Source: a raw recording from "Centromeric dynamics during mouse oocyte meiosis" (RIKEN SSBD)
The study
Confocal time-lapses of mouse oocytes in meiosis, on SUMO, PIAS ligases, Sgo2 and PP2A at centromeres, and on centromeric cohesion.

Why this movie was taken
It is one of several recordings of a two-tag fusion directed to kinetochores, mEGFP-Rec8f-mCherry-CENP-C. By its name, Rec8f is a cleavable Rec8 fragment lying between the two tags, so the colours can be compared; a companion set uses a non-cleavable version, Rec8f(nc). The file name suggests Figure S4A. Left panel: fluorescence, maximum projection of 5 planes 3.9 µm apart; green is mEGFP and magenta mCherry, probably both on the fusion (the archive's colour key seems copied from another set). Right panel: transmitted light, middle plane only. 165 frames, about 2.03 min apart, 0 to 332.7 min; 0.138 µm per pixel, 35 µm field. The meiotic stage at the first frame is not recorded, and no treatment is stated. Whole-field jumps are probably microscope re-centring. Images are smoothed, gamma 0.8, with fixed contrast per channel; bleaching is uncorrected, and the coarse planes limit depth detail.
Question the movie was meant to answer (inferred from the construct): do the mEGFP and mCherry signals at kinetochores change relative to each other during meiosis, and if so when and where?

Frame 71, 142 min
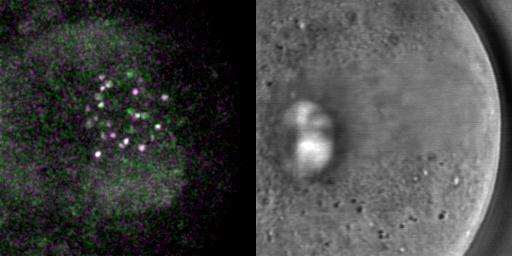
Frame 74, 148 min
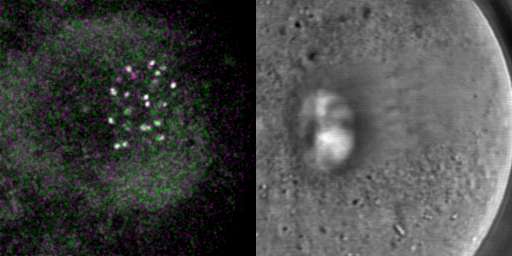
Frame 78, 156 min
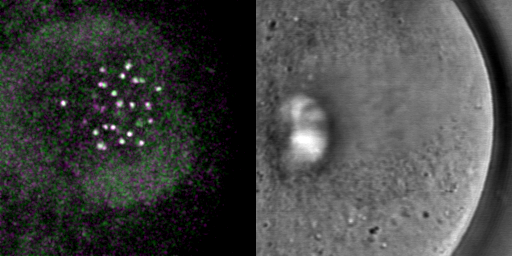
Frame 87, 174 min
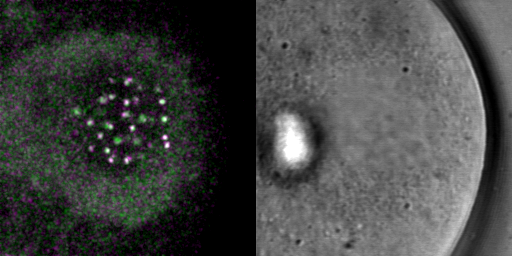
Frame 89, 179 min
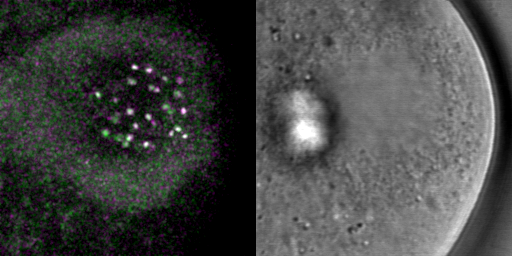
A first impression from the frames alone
The spindle may already have reached the cortex along the optical axis, pole first. Seen: the kinetochore rows give way to close pairs, the granule-poor zone becomes round, and the cortical outline shrinks from about 28 to 23 µm radius. The group stays 12–13 µm from the visible cortex. Established: mouse oocytes are roughly 35–40 µm in radius, and meiosis I spindles often migrate along their axis toward the nearest cortex. Inference: a 23 µm outline at the chromosome plane would be a section far from the equator. The nearest cortex would then lie above or below the chromosomes, in line with the end-on spindle, and the sideways cortical distance in the notes would be the wrong measure. Late lack of sideways migration could then mean completed axial migration. Rolling of the whole oocyte would look similar.

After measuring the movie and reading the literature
Spindle turns end-on; arrival at surface unproven
In this one mouse egg cell the division spindle turned from side-on to nearly end-on while the visible cell outline shrank, which suggests its nearest surface lies along the viewing direction, but depth was not recorded, so arrival at the surface is not shown.

The decisive test cannot be run: neither stage depth nor separate planes nor a cortical stain is available. Whether the spindle reached the cortex pole first is therefore untested. What follows concerns one oocyte.

In meiosis I the mouse spindle usually travels along its long axis to the nearest cortex (PMC8077531; PMC6168559). If that cortex lay above or below the imaged plane, a projected movie would show an end-on array and little sideways migration.

The turn is real, but briefer than described. Rows at frames 50-74 give way to close pairs in a round clear zone at 88-118. From frame 91, 6 of 7 windows show a shared pair direction above a random-rotation null; earlier, 1 of 9 clearly does. Separation is smallest, 1.5-1.7 µm, at frames 91-110 and widens to 2.5 µm, so the spindle later tilts back. Pairs of 2 µm also occur after anaphase in L3 and mut_L6, so the round zone is needed to support an end-on view. The projection could pair unrelated kinetochores, though not easily with one shared direction.

The outline shrank from 29.2 to 26.1 µm; 66 of 69 late frames lie below the early 5th percentile, and matching on rim brightness keeps the difference. The minimum, 25 µm, is partly recovered from, and a second detector gives about 23. The sideways distance was not constant: it fell from 19-20 to 14-15 µm. For plausible oocyte sizes the nearest cortex would be axial, about 7-11 µm from the plate. This is inferred, and the implied shift is about one plane step, so a tracking offset is not excluded.

A refractile droplet moved from over the chromosomes to 13 µm beside them and partly back, following pair separation (rho 0.75, 15 windows; 0.79 on differences, n=7). That suggests rotation of spindle and surroundings, perhaps the whole oocyte rolling. Rolling alone should not shrink the section at constant offset, but granule tracking, the direct test, failed.

End-on phases appear by eye in 3 of 3 other Rec8f movies and, before anaphase, in 0 of 2 Rec8f(nc) movies. The pair test supports L3 and L9 but not L7's round-zone windows. L3 then divides along the viewing axis. Numbers are too small to implicate the construct.

The warning about sideways distance is sound. The biology is known, completed migration is not shown (0.25), and the source paper could not be read.

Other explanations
(1) Whole-oocyte rolling, about 0.5 as a contributor. SEEN: a refractile body (probably an injection-oil droplet; inferred) goes from +5 µm right of the chromosome centroid early (few detections: 6 and 5 frames) to -13 µm at 91-110 and -8.5 µm at the end. Its displacement follows pair separation: rho 0.75 over all 15 windows; 0.90 over the 8 windows after frame 80 (chosen after seeing the data); 0.79, p=0.04, on first differences, n=7. This suggests co-rotation but does not separate spindle from whole oocyte. AGAINST rolling alone: at constant lateral offset (9-12 µm) rolling a sphere should not reduce section radius; it fell 3-4 µm. This assumes a sphere, good fits, and chromosomes in the imaged middle plane.
(2) Spindle swinging within a still oocyte, about 0.2-0.3. PMC8077531 states mouse MI spindles do not rotate in metaphase. Unresolved, since granule flow failed.
(3) Focus or stack re-centring, about 0.4 for the radius change. Radius correlates only weakly with droplet size (rho -0.26), droplet brightness (0.16) or rim brightness (-0.23, p=0.06), and matching keeps the drop. A sustained one-plane tracking offset is not excluded.
(4) Oocyte shape change, about 0.1: no direct test.
(5) Projection: five planes are flattened, so unrelated kinetochores at different depths can look paired. The random-rotation null tests for a shared direction and rejects chance in 6 of 7 late windows, but windows share the same slowly changing array, so they are not independent.

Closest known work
PMC8077531 (passages opened) is the nearest: it states that the mouse MI spindle migrates straight to the closest cortex along its long axis and does not rotate in metaphase. Same expected pole-first approach; it measured only spindles parallel to the observation plane, so axial cases are left out.
PMC6168559 (opened): spindle migrates to the cortex 4-7 h after GVBD; most are perpendicular at anaphase onset; midzone-to-cortex 23.8 µm perpendicular, 7.1 µm non-perpendicular. The 7-11 µm inferred here is nearer the non-perpendicular value, which counts against simple pole-first arrival. It had labelled spindles and known distances.
PMC11423871 (passages opened): selects metaphase II spindles within about 30 degrees of the optical axis; end-on views are a known imaging case.
PMC12457643 (passages opened): records deep stacks, the missing measurement here.
PMC8448345 (abstract only): rotation in meiosis II.
Left as new: only an individual recording of an apparent side-on to end-on turn, cause unknown.

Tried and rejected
Granule flow by phase correlation and template matching with a null: an imposed shift was recovered exactly, but too few real matches beat the null. Focus-jitter links to radius: weak. Unconstrained RANSAC circles in main and four other movies: unstable, not used. Haze as a depth cue: rose before the turn; in L7 confounded by expression. Spread of kinetochore positions: too isotropic. Pair vector as sole evidence of an end-on view: rejected, since 2 µm pairs also occur after anaphase. Eight literature searches.

